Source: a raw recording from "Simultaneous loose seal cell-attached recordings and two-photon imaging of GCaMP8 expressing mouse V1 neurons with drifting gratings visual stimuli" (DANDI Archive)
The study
Layer 2/3 neurons of mouse primary visual cortex express one of several green calcium sensors by AAV. Lightly anaesthetised mice see drifting gratings during two-photon imaging, while a loose-seal pipette records one neuron's spikes. The study asks how quickly and sensitively each sensor reports action potentials.

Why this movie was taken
It is one of many such recordings, not chosen for what it shows. Male mouse 479115, jGCaMP8m (brighter when calcium rises, in cell bodies and neuropil), logged depth 120 µm. Top panel: fluorescence, fixed contrast. Bottom: same field, smoothed dF/F against each pixel's 25th percentile in this clip, black -9.5%, white +113.2%. The recorded pyramidal neuron is about 14% from left, 67% from top of each panel; its one detected spike is at 22.0 s (threshold detection, approximate). Pixels 0.42 µm. Imaged at 122 Hz, 30 raw frames averaged per frame (about 0.25 s), so fast kinetics are blurred; 0-59.53 s is an excerpt. Motion-corrected by the authors; no bleaching correction by the archive processors. Gratings last 2 s, starting at 1.7 s and every 4 s: 225, 180, 90, 270, 0, 270, 270, 135, 90, 180, 90, 45, 315, 0, 270° (last one cut by clip end).

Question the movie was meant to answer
Does fluorescence in cell bodies or neuropil change, where and when, relative to the gratings and the recorded spike?

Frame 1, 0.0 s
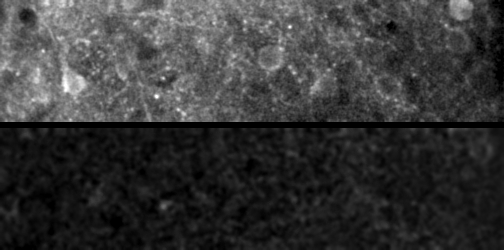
Layer 2/3 of primary visual cortex is a dense mesh of pyramidal cells, interneurons, dendrites and axons. Here many of these carry jGCaMP8m, a calmodulin-based sensor that brightens when calcium binds. In these neurons a spike opens voltage-gated calcium channels, so somatic calcium rises quickly and then falls as buffers, pumps and exchangers clear it. Neuropil signal pools calcium from many axons, boutons and dendrites, so it can follow local input and population activity even while nearby somata are silent. Many mouse V1 neurons prefer particular grating orientations or directions, so each grating should recruit only a subset of cells, and the pipette offers a spike-timing check for one of them.

At 0.0 s, before the first grating, the tissue is near rest. The recorded pyramidal cell is bright in raw fluorescence, with a process rising from it, but dF/F there is low, so its brightness probably reflects sensor level or resting calcium rather than firing. Several other somata show a brighter rim around a dim centre, as expected for a sensor mostly excluded from the nucleus. Dark gaps are probably vessels or unlabelled cells. Only faint dF/F patches stand out, including one beside a bright punctum, possibly spontaneous activity or noise.

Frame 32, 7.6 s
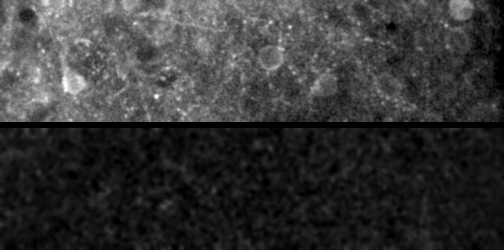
Visual drive probably reaches a few neurites and, more weakly, the neuropil at the start of each grating, while no cell body rises clearly above its surroundings. At 2.0-2.2 s (225°) and more strongly at 5.9-6.4 s (180°), a short branched process and bead-like spots near the recorded neuron's ascending process brighten, together with a short upright neurite mid-field. Diffuse neuropil lifts with them, by about 4% and 9%. All fade within about 1 s, well before the gratings end, so the response is to onset rather than sustained. The two neurites also flicker weakly at 0.7-1.0 s, before any grating, so they are not purely visual. Spiking axons or dendrites could produce this through voltage-gated channels, and synaptic input could do so through NMDA receptors; whose neurites these are is unclear. An oblique neurite nearby stays faintly visible between gratings, so a small focal shift may contribute there.

The recorded soma rises no more than the neuropil around it, consistent with its lack of detected spikes so far. The patch beside the bright punctum persists across gratings and gaps, making a brief spontaneous transient there unlikely.

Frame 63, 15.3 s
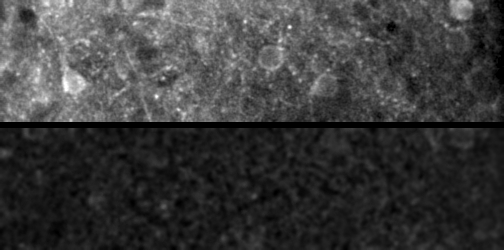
The ringed mid-field neuron fires its first strong burst as the 90° grating ends. Its calcium starts up at 11.6 s and reaches about 80% at 11.8 s, brighter in the cytoplasmic rim than over the nucleus, then falls to about 26% by 12.0 s. Late spiking on a grating cycle or an offset response could both explain that timing. Earlier in the grating, at 10.1 s, its response was weak: calcium rose mainly in the branched process near the recorded neuron's ascending process, the short upright neurite, a compact structure beside a dark gap that is probably a soma, and the rims of a few somata.

A second wave follows offset. The ringed far-edge soma peaks at 12.0 s, and by 12.3 s a set of widely scattered puncta flares, probably boutons, while neuropil lifts by about 12%. All this subsides by 13.0 s.

The 270° grating, by contrast, mainly drives the two neurites and diffuse neuropil (14.0-14.5 s), with little in somata. Signals are near baseline by 15.3 s with the grating still on. The recorded soma stays within the neuropil lift, consistent with no detected spikes.

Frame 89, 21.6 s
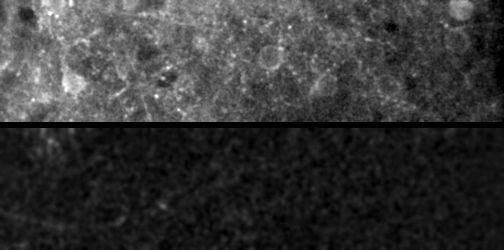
The ringed mid-field neuron responds to the 0° grating, probably in two bouts. Calcium rises slightly in its rim at 18.0-18.2 s, then jumps to about 50% at 18.7 s, about 1 s after onset, before falling to about 20% at 18.9 s and near baseline by 19.4 s. The gratings drift at 1 Hz, so the second bout could follow the next passing cycle. Neighbouring somata stay near baseline. Since this cell also fired with 90°, it may not be sharply tuned.

Neurites can become active without a grating. The branched process near the recorded neuron's ascending process and the short upright neurite brighten together at 17.0, 19.9 and 20.7 s, all in gaps, as well as at the 0° onset. This weakens the earlier idea that they simply follow orientation or stimulus onset. Their repeated pairing suggests strong shared input, or perhaps branches of one cell.

A faint, long process also appears below the recorded soma by 21.4-21.6 s; focal drift could contribute. The recorded soma remains flat, as expected just before its only detected spike at 22.0 s.

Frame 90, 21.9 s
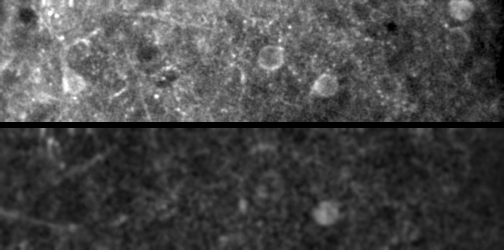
About 0.2 s into the second 270° grating, calcium probably rises across the local population. The diffuse neuropil signal lifts by about 12% over much of the field, consistent with many axons and dendrites being driven together. One soma right of mid-field brightens most, by nearly 50%, probably from a spike or short burst, and the ringed soma nearby gains a weak rim. The short upright neurite and its branched partner also respond. These somata showed little response to 270° at 14.0 s, so input or cortical state probably varies between trials.

The recorded soma and the dark gaps keep their usual contrast, so a focal shift is unlikely to explain the rises, although it could affect fine processes such as the long oblique ones that become clearer.

The recorded soma shows no rise of its own; at about 4% it lags the neuropil around it, while the process passing just below it stays visible. Its spike falls approximately within this frame's averaging window, so the calcium response may be yet to appear.

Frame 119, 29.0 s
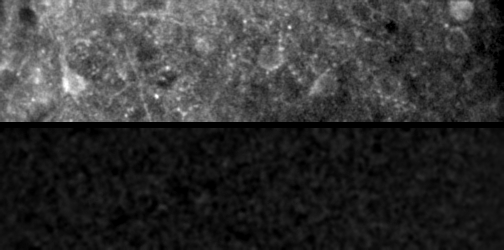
The recorded neuron probably shows a small calcium rise from its one spike. At 22.1 s its rim brightens around a dim nucleus, about 5% above what the surrounding neuropil predicts, and this excess fades by about 22.9 s. It is small and coincides with the grating's onset response, so leaked neuropil signal remains an alternative.

The ringed mid-field neuron fires to both 270° gratings. It reaches about 55% at 22.1 s, one frame after the soma to its right, which is already fading; on the next trial it climbs from 26.3 s to about 100% at 26.8 s, while that neighbour stays within the neuropil lift. The same direction thus recruits overlapping but not identical cells, perhaps through variable cortical state. Its two responses take about 1 s or more to fade, through calcium clearance and sensor unbinding.

Diffuse neuropil lifts by about 14-16% in both gratings. Scattered puncta, the set seen at 12.3 s, brighten at 24.3 s, about 0.6 s after offset, and strongly at 26.6-27.3 s, so they are probably boutons firing together. By 29.0 s the field is quiet.

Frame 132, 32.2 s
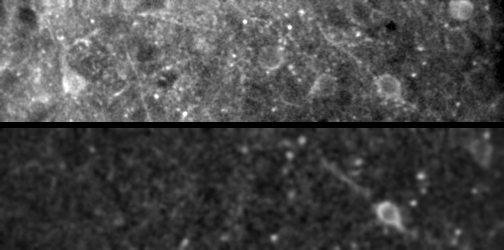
A previously quiet neuron becomes strongly active about 0.5 s after the 135° grating ends. At 32.2 s, calcium fills its cytoplasmic rim, spares the nucleus, and lights the processes leaving both poles, including a long straight one that is probably a dendrite. A spike burst spreading into the dendrites would explain this; the cell was near baseline at 31.7 s. The recorded soma, the dark gaps and neighbouring rims keep their contrast, so defocus is an unlikely cause. An offset response or spontaneous firing could be.

Scattered puncta light up at the same time. They are the same set that flared at 12.3, 24.3 and 27.1 s, when this cell was not active, so they are probably not simply its own boutons; more likely they belong to another axon or group of axons that fires around the same moment.

During the grating, only neurites respond: at 30.0 s, 0.3 s after onset, the familiar pair and a short oblique neurite brighten, and they fade by 30.5 s. Their response to another orientation suggests broad tuning with brief onset drive. The recorded soma stays within the neuropil signal, consistent with no detected spikes.

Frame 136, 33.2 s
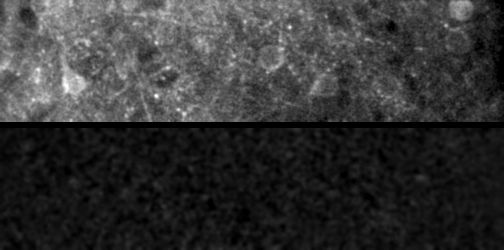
The neuron's post-grating signal disappears within about half a second, and the field is quiet by 33.2 s, still about 0.5 s before the next grating. Its bright cytoplasmic rim falls from about 60% at 32.2 s to 40% at 32.5 s and under 15% at 32.7 s, becoming a dimmer disc that includes the nuclear region, while its long process stays visible until 32.5 s. Pumps, exchangers and fast sensor unbinding could produce this decay, with calcium outlasting in the nucleus perhaps filling the disc.

The spike-burst reading remains the best one. Many scattered puncta stay bright or strengthen at 32.5 s, as the soma is already fading, and go together by 33.0 s. The recorded soma and dark gaps keep their contrast through this, so a brief focal excursion does not account for it. The puncta probably are boutons with a shared drive of their own, firing slightly later or longer than this cell.

The recorded soma remains flat, consistent with no detected spikes.

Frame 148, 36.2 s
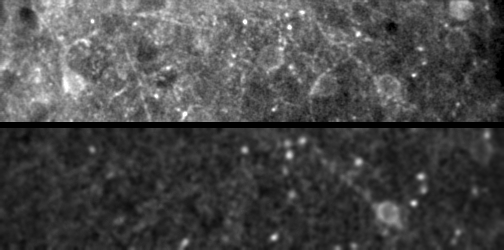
The second 90° grating drives different elements in turn. About 0.5 s after onset (34.2 s), calcium rises in the familiar neurite pair and a ringed soma near the far edge. The neurites weaken by 34.9 s, while this soma dims to near baseline at 34.7 s and then rises again to about 30% at 35.2 s, along with the soma beside a dark gap and faint neuropil. The two peaks lie about 1 s apart, matching the grating's 1 Hz drift, so spiking may follow its cycles, though two peaks are thin evidence. The ringed mid-field neuron, which fired strongly around the end of the first 90° grating, barely responds. Somatic signals are low by 35.7 s.

At 36.2 s, about 0.5 s after offset, another neuron brightens in its cytoplasmic rim, with a dendrite-like process and scattered puncta. This is the cell active at 32.2 s, at the same delay, which supports an offset or rebound spike burst. Static structures keep their contrast, so a recurring focal shift is unlikely. The puncta have also flared without this cell, so they are probably not just its own boutons.

The recorded soma stays flat, consistent with no detected spikes.

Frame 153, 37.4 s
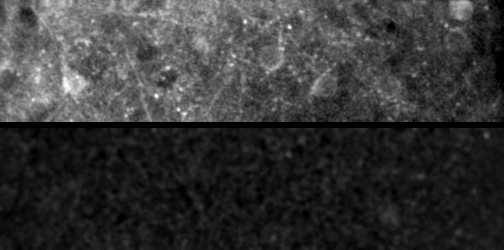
The neuron probably fires a real burst after the grating and keeps some activity going for about half a second. At 36.4 s, about 0.7 s after offset, its cytoplasmic rim and long dendrite brighten sharply, to nearly 90%, while neighbouring somata stay flat and most scattered puncta barely change. A calcium rise in this one cell explains that. The rim falls within about 0.25 s to a dimmer, nucleus-filling disc, much as it did after the 135° grating. Cytosolic clearance and fast sensor unbinding could give the quick fall.

The disc then holds at about 45% until 36.9 s, falls at 37.1 s and is almost gone by 37.4 s. The puncta hold and fade on the same schedule. Static structures, including the recorded soma and the dark gaps, keep their contrast, so refocusing is not needed; further spikes, or slower nuclear calcium, could sustain the disc. Because the puncta do not follow the soma's peak, the idea that they are its own boutons stays weak.

The recorded soma stays flat, consistent with no detected spikes.

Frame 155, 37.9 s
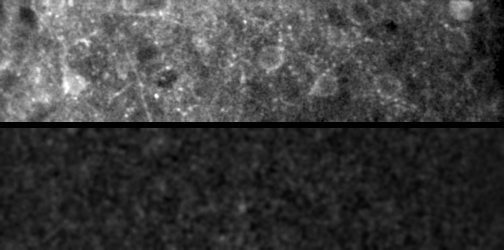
The local circuit is only beginning to respond about 0.2 s into the second 180° grating. The tissue is quiet before onset at 37.6 s. By 37.9 s, the neuropil signal is slightly higher across much of the field and the short upright neurite mid-field has begun to brighten, by about 30%, as it often has soon after grating onset. Its usual partner, the branched process near the recorded neuron's ascending process, rises too, but more faintly, by roughly half as much. Visual drive reaching many axons and dendrites could cause all of this, and the shared timing again suggests common input to the two neurites.

No soma responds clearly. Several somatic rims stand out in raw fluorescence, with no matching somatic rise in dF/F, and static structures keep their usual contrast, so neither spiking nor a marked focal shift needs to be invoked. The neurites leading the somata would fit synaptic or axonal activity arriving before local cells fire.

The recorded soma stays flat, consistent with no detected spikes.

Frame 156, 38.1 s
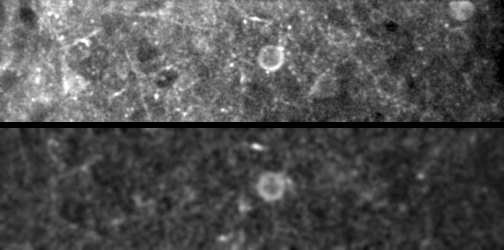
The ringed mid-field neuron has probably fired a spike burst about 0.4 s into the second 180° grating. Calcium jumps within one frame throughout its cytoplasmic rim, to nearly 60%, and stays lower over the nucleus, as expected when voltage-gated channels load the cytosol of a cell whose sensor is mostly excluded from the nucleus. This cell has already fired with 90° (11.8 s), 0° (18.7 s) and 270° (22.1, 26.6 s), so it looks broadly tuned, though it stayed close to its surroundings during the first 180° grating.

A short neurite above it brightens even more, and a spot beside its rim also lights up; whether either belongs to this cell is unclear. The branched process near the recorded neuron and the upright neurite brighten strongly together. Neuropil lifts by about 17%, among the largest rises so far, consistent with broad visual drive.

Two somata further right sink into this brighter neuropil with no rise of their own. The ringed soma was already sharp before its rise, so focus is not its cause. The recorded soma rises less than the tissue around it, consistent with no detected spikes.

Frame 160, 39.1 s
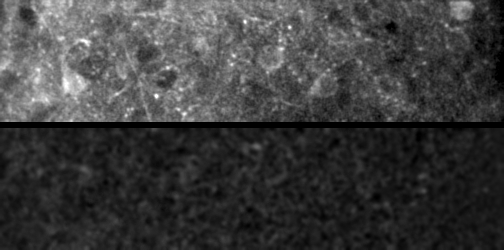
The ringed mid-field neuron clears its calcium while the 180° grating is still on, so its firing was probably one brief onset burst. Its bright cytoplasmic rim becomes a nearly even disc at 38.4 s, a faint, centrally weighted disc at 38.6 s, and is close to baseline by 38.9 s. Cytosolic calcium thus falls first and nuclear calcium outlasts it; even sparse nuclear sensor can show this in dF/F. Its outline stays recognisable throughout, so nuclear lag explains the disc better here than defocus. In hippocampal neurons the nuclear envelope itself adds no measurable delay (PMC1950097), so diffusion distance or slower buffering and clearance in the nucleus are more likely reasons.

The short neurite above stays bright to 38.4 s and is still faintly visible at 39.1 s, outlasting the soma. The familiar scattered puncta, some along a beaded line above the soma, appear from 38.1 s, peak at 38.4 s and fade by 38.9 s, slightly later than the soma's onset. They are probably boutons firing together, since the same set has flared repeatedly with no change in static structures. The recorded soma stays below the neuropil around it, consistent with no detected spikes.

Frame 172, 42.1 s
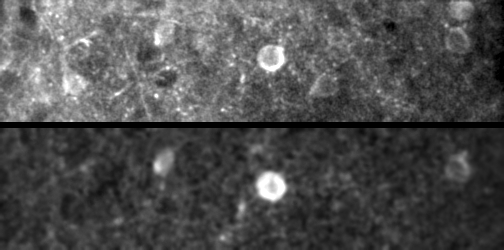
Several neurons probably fire together about 0.4 s into the third 90° grating. The ringed mid-field neuron shows its strongest calcium rise yet, saturating its cytoplasmic rim with a smaller rise over the nucleus, as expected from a spike burst. A soma beside a dark gap brightens, as does the ringed far-edge soma, which also responded to 90° at 34.2 s. The former is probably the compact structure seen with 90° at 10.1 s, so these two cells may favour this orientation. The mid-field neuron also responds to 180° and 270°, so it looks broadly tuned, with response size varying between trials. The neighbouring soma to its right stays flat and sharp, arguing against a focal shift.

The short upright neurite brightens, with its branched partner fainter, and diffuse neuropil signal lifts, consistent with shared visual drive. Before this, the field is quiet through the gap: the post-grating burst seen after 135° and 90° does not visibly recur after 180°, so it is not a general offset response. The recorded soma stays flat, consistent with no detected spikes.

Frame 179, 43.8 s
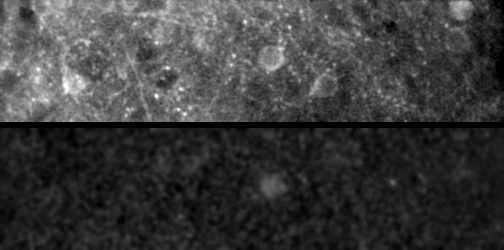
The ringed mid-field neuron probably keeps firing well beyond onset this time, unlike its brief burst to 180°. Its calcium saturates the display over the whole soma, nuclear region included, from 42.3 to 43.0 s, then drops sharply at 43.3 s with the grating still on. A dim disc without a rim lingers at 43.8 s, just after offset, again fitting fast cytosolic clearance and slower nuclear loss. The short upright neurite declines steadily and is little above the neuropil by 43.0 s, so it does not share this prolonged activity.

The soma beside the dark gap weakens after its first peak, then peaks again at 43.0 s; the far-edge soma follows at 43.3 s. Each second peak comes about 1 s after the first, the period of the 1 Hz grating. The far-edge cell also peaked twice during the previous 90° grating, which strengthens the idea of cycle-locked spiking. Scattered puncta, some along the beaded line above the mid-field soma, build from 42.3 s, peak at 43.0 s and fade by 43.8 s. They are probably coactive boutons, the same set seen in earlier events. The recorded soma rises less than the surrounding neuropil, consistent with no detected spikes.

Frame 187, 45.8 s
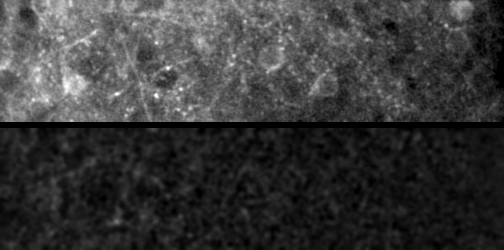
The ringed mid-field neuron finishes clearing its calcium during the gap after the third 90° grating. The dim disc shrinks and fades through 44.0 s, leaves only a trace at 44.5 s and is gone by 44.8 s, about 1.5 s after the sharp drop at 43.3 s. This tail outlasts the one after its brief 180° burst, as expected if longer firing loaded more calcium into the nucleus and buffers, although a few late spikes could also prolong it.

The neuron that brightened after the earlier 90° grating shows no comparable rise at 44.5 s, and the scattered puncta also stay quiet after this offset, so such post-grating bursts are not a reliable offset response to this orientation and may be spontaneous.

At 45.8 s, about 0.1 s into the 45° grating, faint signal appears in the branched process near the recorded neuron's ascending process and in a spot nearby. This process has brightened at the onset of every earlier grating, so early visual drive is likely, although it also flickers in gaps, as at 45.0 s. The recorded soma stays flat, consistent with no detected spikes.

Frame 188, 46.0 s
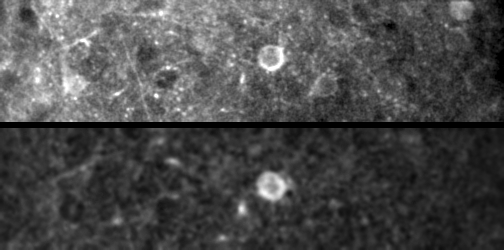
The ringed mid-field neuron has probably fired another spike burst, now about 0.3 s into the 45° grating. Its calcium jumps within one frame from near baseline to a bright cytoplasmic rim, with a smaller rise over the nucleus, as at 180° onset. It has now responded to 0°, 45°, 90°, 180° and 270°, which strengthens the case for broad tuning. It might be an inhibitory interneuron: parvalbumin and VIP cells of mouse V1 layer 2/3 are more broadly tuned than pyramidal cells (PMC4460767), but nothing here identifies its type.

The short upright neurite brightens with it, by nearly 80%, and its branched partner by about half as much. Neuropil lifts by about 14%, consistent with broad visual drive. A short neurite beside the soma at the dark gap also lights up. That soma and the far-edge soma rise no more than the neuropil, consistent so far with their favouring 90°.

The neighbouring soma on the right shows no rise of its own, so neither general drive nor a small focal shift would explain so selective a response. The recorded soma stays below the surrounding neuropil, consistent with no detected spikes.

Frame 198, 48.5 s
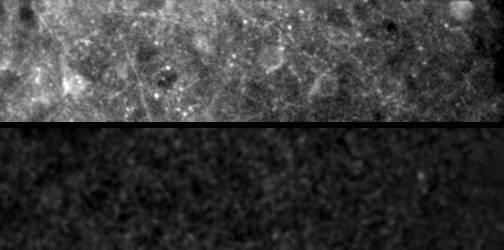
The ringed mid-field neuron probably fires in two bouts during the 45° grating, a stronger early one and a weaker later one. Its calcium saturates the whole soma at 46.2 s, including the nuclear region, so firing or nuclear calcium entry continued after the first rim. It falls to a dimmer, rimless disc by 46.7 s and about 36% at 47.0 s, then recovers to about 62% at 47.2 s with a slightly brighter rim, as fresh calcium entry into the cytosol would give. The short upright neurite fades and faintly returns alongside it. The peaks lie about 1 s apart, the period of the 1 Hz grating, so cycle-locked spiking is plausible here too.

Calcium has fallen to about a quarter by 47.7 s, as the grating ends, and only a trace is left by 48.5 s. At 48.2 s, about 0.5 s after offset, the familiar scattered puncta flare with no strongly active soma, repeating the delay seen after earlier gratings; boutons of a cell outside this plane could do this. The soma beside the dark gap and the far-edge soma never clearly rise, supporting their preference for 90° over 45°. The recorded soma stays near the neuropil level, consistent with no detected spikes.

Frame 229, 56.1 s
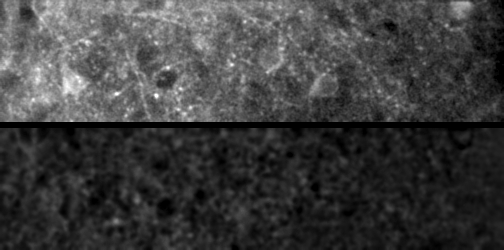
The local population stays mostly quiet through the 315° grating and the second 0° grating, but not wholly. About 0.4 s after 0° onset (54.1-54.4 s), the ringed mid-field neuron shows a weak rise, about 19% against 7% in the tissue around it, so a few spikes are likely; it had fired more strongly with 0° at 18.7 s. It shows no such rise with 315°. It is at baseline 1.2 s into each (50.9 and 54.9 s), so neither grating drives prolonged firing.

The short upright neurite responds to both, at 49.9 s and more strongly at 54.1 s, with its branched partner, while neuropil lifts by only about 5%, consistent with weak visual drive. The pair also flashes at 53.1 s, in the gap, so spontaneous activity continues.

The neuron that brightened about 0.5 s after 135° and 90° stays silent 0.4 to 0.5 s after both gratings (52.2 and 56.1 s), including 315°, which shares the 135° orientation, further weakening the offset idea. An oblique neurite near the recorded soma is visible across grating and gap, so slow focal drift may contribute there. The recorded soma follows the neuropil, consistent with no detected spikes.

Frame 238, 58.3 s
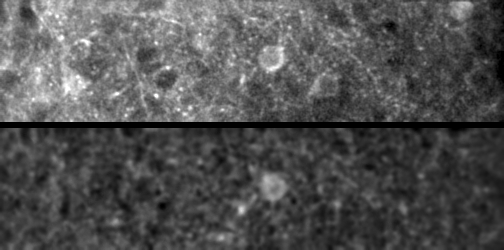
The ringed mid-field neuron has probably begun another spike burst, now to the fourth 270° grating. About 0.4 s after onset (58.1 s), calcium rises in its cytoplasmic rim, and by 58.3 s it is brighter, at about 57%, and spreading over the nuclear region. Further spikes and lagging nuclear calcium could both contribute. The rise is similar to its 270° response at 22.1 s but weaker than to 45° or the third 90° grating.

Just before, the gap was not silent. At 56.3 s, about 0.6 s after the 0° grating ended, the familiar scattered puncta flared and neuropil lifted by about 10%, gone by 56.8 s; this is the same delay as after several earlier gratings. The upright neurite and its branched partner also flashed at 57.3 s.

The upright neurite is already near its peak at 58.1 s and stays bright as the soma rises, so it leads. A faint oblique link toward the soma appears at 58.3 s, but whether it is this cell's dendrite or a passing process is unclear. Neuropil lifts by about 18%, consistent with shared visual drive.

The soma to the right, active with 270° at 21.9 s, stays silent. The recorded soma rises less than the neuropil around it, consistent with no detected spikes.

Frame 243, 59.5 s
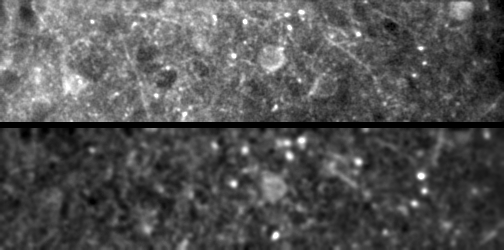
The ringed mid-field neuron probably fires a second bout during the fourth 270° grating. Its calcium falls by about half by 58.5-58.8 s, barely above the bright neuropil, then its cytoplasmic rim brightens again at 59.0 s, about 1.3 s after onset. It stays at about 60% to the end of the clip at 59.5 s; only the rim weakens slightly as the nuclear region gains, so spiking probably continues while nuclear calcium builds. Its peaks lie about 0.7 to 1 s apart, again compatible with cycle-locked spiking to the 1 Hz grating.

Neuropil remains high, at 16-19%, so population drive is sustained rather than a brief onset response, and the short upright neurite partly recovers by 59.5 s. The familiar puncta around the soma and farther right strengthen steadily from 58.5 s to their brightest level in the clip. Because the same set has flared repeatedly, including without this soma, they are probably boutons of other, coactive axons. Fine structure elsewhere also changes by 59.5 s, so movement or refocusing may add to the latest puncta and oblique processes. The recorded soma stays below the neuropil around it, consistent with no detected spikes.

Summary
Layer 2/3 neurons turn visual drive into spikes. Spikes open calcium channels, and jGCaMP8m brightens until pumps, exchangers and sensor unbinding restore baseline. Activity here was sparse in somata but present in neuropil at nearly every grating onset. A short upright neurite and a branched process brightened together at onsets (6.1, 10.1, 14.0 s) and also in gaps (17.0, 20.7 s). The ringed mid-field neuron dominated: it fired with 90° (11.8, 42.1–43.0 s), 0° (18.7 s, weakly 54.1 s), 270° (22.1, 26.8, 58.3–59.5 s), 180° (38.1 s) and 45° (46.2, 47.2 s). A soma beside a dark gap and a far-edge soma favoured 90° (42.1, 43.0–43.3 s). Another neuron burst after gratings ended (32.2, 36.4 s). A set of puncta, probably boutons, flared together both during gratings (27.1, 43.0 s) and after them (12.3, 48.2, 56.3 s). Most somatic signals cleared within about 1–2 s (29.0 s). At 59.5 s the ringed soma was still bright and the puncta were at their brightest.

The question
Largely answered. Fluorescence changes in both compartments. Neuropil lifts within about 0.5 s of nearly every grating, by about 4–7% for 225°, 135°, 315° and 0° and up to 16–19% for some 180°, 90° and 270° trials. Somatic rises are sparse, usually appear 0.2–0.5 s after onset, sometimes about 1 s in or at offset (18.7, 11.8 s), and are clearest in the ringed neuron. Some activity falls outside gratings (20.7, 32.2, 36.4 s). The recorded soma probably shows a small rise with its one spike: at 22.1 s it stands about 5% above the level its surroundings predict, the largest such excess and one-frame step in the clip, and shaped like its rim. It coincides with a grating onset and is a single event, so confidence is moderate. In another jGCaMP8m recording from this mouse, two spikes raised the soma by about 20% at the same averaging; under population-imaging conditions many single spikes go undetected (PMC8060029). Focus drifts slowly through the clip, but the brief soma and puncta events occur without loss of contrast in static structures, except perhaps at 59.3–59.5 s.

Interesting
1. The ringed mid-field neuron responds to five directions, yet not on every trial, and peaks about 1 s apart within some gratings (46.2 and 47.2 s; 58.3 and 59.0–59.3 s), the period of the 1 Hz drift. It may be a broadly tuned cell, perhaps an interneuron; parvalbumin and VIP cells are more broadly tuned than pyramidal cells (PMC4460767). Confidence is moderate for broad tuning and low for cell type and cycle-locking. Repeated trials at full frame rate, varied temporal frequency and an interneuron marker would test this.

2. Its signal changes from a bright rim to a centrally weighted disc in nearly every event (38.1–38.6 s, 43.3–44.0 s, 46.0–46.7 s), suggesting that nuclear calcium outlasts cytosolic calcium. Confidence is moderate to high for the timing, since out-of-focus cytoplasm should not outlast the rim, but low for the mechanism: uncaging in hippocampal neurons found no measurable delay at the nuclear envelope (PMC1950097). Fast volumetric imaging with separate nuclear and cytosolic sensors would test it.

3. The scattered puncta flare as one set, about 0.5–0.8 s after 6 of 14 completed gratings (12.3, 24.3, 32.5, 36.2, 48.2, 56.3 s) and also during several gratings. They may be boutons of one axon, or of synchronised axons, giving unreliable rebound or spontaneous bursts; the neuron active at 32.2 and 36.4 s joins only two of these, so it is probably not their only source. Confidence is high for their synchrony and low for its cause. Randomised grating durations, many repeats and axon tracing would separate these.

